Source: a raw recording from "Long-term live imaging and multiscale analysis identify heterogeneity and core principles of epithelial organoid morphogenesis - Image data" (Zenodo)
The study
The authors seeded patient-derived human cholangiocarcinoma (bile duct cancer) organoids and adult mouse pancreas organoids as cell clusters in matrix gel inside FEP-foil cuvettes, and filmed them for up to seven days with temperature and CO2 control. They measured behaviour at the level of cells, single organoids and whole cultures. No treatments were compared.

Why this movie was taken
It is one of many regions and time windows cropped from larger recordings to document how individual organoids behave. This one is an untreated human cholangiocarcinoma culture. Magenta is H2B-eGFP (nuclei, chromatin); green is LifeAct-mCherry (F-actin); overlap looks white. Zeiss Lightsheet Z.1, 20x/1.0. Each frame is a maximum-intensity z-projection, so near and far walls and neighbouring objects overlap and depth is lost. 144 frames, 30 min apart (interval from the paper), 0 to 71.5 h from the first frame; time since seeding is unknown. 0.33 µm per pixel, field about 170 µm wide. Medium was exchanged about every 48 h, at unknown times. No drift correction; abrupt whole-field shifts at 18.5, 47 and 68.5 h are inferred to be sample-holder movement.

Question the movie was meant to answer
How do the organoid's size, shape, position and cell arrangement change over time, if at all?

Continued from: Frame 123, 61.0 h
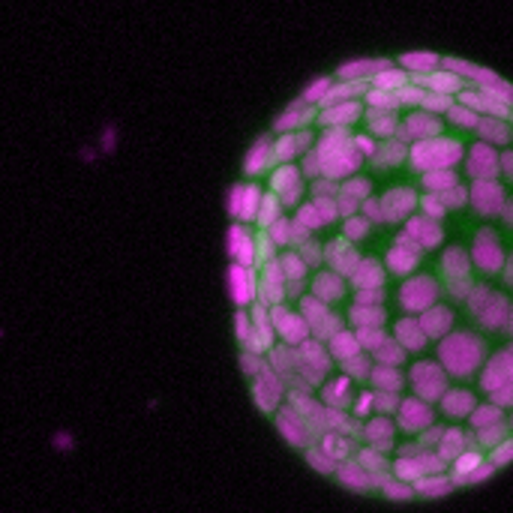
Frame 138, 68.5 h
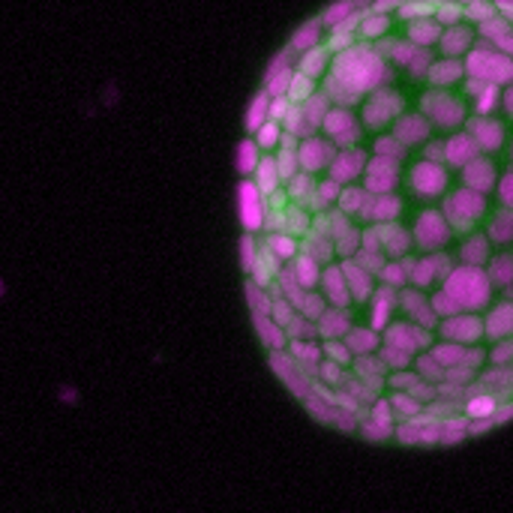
The epithelium is still inflating, but at less than half its previous rate, so inflow is probably approaching balance with leakage and rising wall tension. Its long axis grows from about 147 to 156 µm by 67.0 h, roughly a fifth more volume if the other axes kept pace. One pole supplies nearly all the advance and large wall nuclei travel with it, as expected of unequal resistance. By 68.5 h that pole is cropped and the detached nuclei have shifted about 15 µm with the organoid, so final length is unknown; the visible contour shows no collapse.

On the straight flank, the apical LifeAct line bends inward from 66.0 h and becomes a patchy mesh among crowded nuclei, perhaps a local fold or contracting cells. Misregistration may exaggerate its last appearance.

Division continues: bright chromatin bars resembling metaphase plates appear at 62.0, 66.0, 67.0 and 68.5 h. The LifeAct spot dwindles; the persistent bright nucleus remains.

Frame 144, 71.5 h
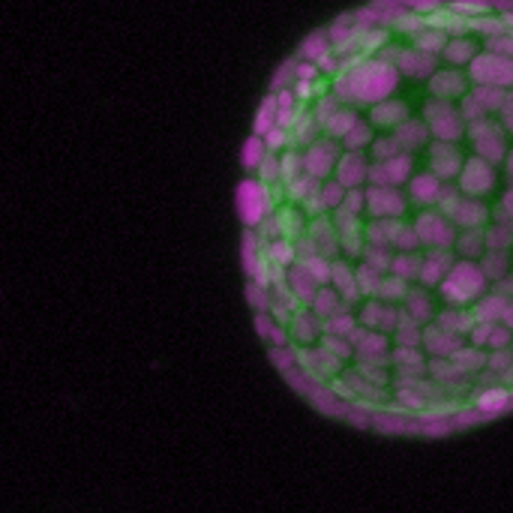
The epithelium stops inflating and probably begins a third deflation, with fluid leaving the lumen faster than it enters. After 70.0 h the uncropped pole retreats roughly 4 µm relative to the gel debris. At the opposite pole, still cut off, the rim and apical LifeAct arc also move inward, so both ends shorten. The loss is small so far, and no breach is visible.

On the straight flank, LifeAct spreads into a longer, wavy band inside the rim nuclei and over both shoulders by 71.5 h, as expected of an apical side buckling as tension drops. The mesh lasts through this interval, so misregistration cannot explain it. Detached nuclei fade too, making the dimmer H2B an imaging effect rather than chromatin loss.

Division continues: paired bars about 8 µm apart at 70.0 h resemble anaphase, and a compact chromatin plate appears nearby at 70.5 h. Slow filling and abrupt leakage, with proliferation throughout, best summarise this organoid.

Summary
This bile duct cancer organoid behaves as a polarized epithelial sac. Nuclei lie toward the basal rim, and LifeAct marks probable apical cortices around a lumen. Its size probably reflects the balance of fluid secretion, leakage and wall tension, with division adding cells more slowly.

The compact, two-lobed cluster rounded up by 3 h and inflated to about 85 by 100 µm by 9 h. It deflated in steps, probably rolling meanwhile, collapsed quickly from 14.5 to 16.5 h to about 51 by 63 µm, and refilled to a plateau of about 87 by 96 µm at 24.5–27.5 h. A second, milder deflation ran to about 31.5 h. For the next 10 h the cells divided and rearranged while the organoid gained only about a third in volume. A second refilling, clear by 43.5 h, opened one lumen ringed by LifeAct. The cyst then grew to about 156 µm long by 67 h, slowed, and probably began a third deflation after 70 h. Likely mitoses recurred from 25.5 h onward, confirmed where chromatin plates split. Neither secretion nor leakage was seen directly.

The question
The movie answers this partly. Size clearly cycles: compact at 0 h, inflated at 22.5 h, thick-walled at 41.5 h, larger than before at 51 h. Shape goes from two-lobed to round, then to an elongated cyst with one flattened flank (71.5 h). Cells alternate between a stretched single layer with sparse nuclei (22.5 h) and crowded, probably taller cells around converging F-actin (41.5 h). Position changes mostly with the sample, because the detached nuclei share the large displacements. Even so, the organoid's centre shifts about 20 µm relative to them between 3 and 25 h, then hardly moves until about 46 h. Lopsided inflation and recoil account for part of this; active migration is not shown. Late growth is lopsided too. Final size is uncertain because the organoid is cropped after 52 h. Volumes assume depth followed, and cell numbers and lumen breaches cannot be resolved in projection.

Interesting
1. Leakage did not follow a fixed size. Two deflations began at long axes of roughly 96–105 µm, yet the third cycle reached about 156 µm. Added cells may lower the strain on each junction, or junctions may have strengthened. The size difference is certain; the cause is a guess, and medium exchange could contribute. Test with a luminal dye, a ZO-1 reporter, logged exchanges and blocked division.

2. Some nuclei are much larger than their neighbours, notably at 71.5 h. They could be polyploid cancer cells, although flattening or overlap could mimic this. Confidence is moderate to low. Measure three-dimensional nuclear volume and DNA content, and track divisions for failed cytokinesis.

3. One pole supplied most late growth while a flank stayed straight and gathered apical LifeAct. Stiffer matrix, an unseen neighbour or local contractility could explain this. I am fairly sure of the asymmetry, but not its cause. Track beads in the gel, image a wider field, and inhibit or laser-cut actomyosin at that flank.

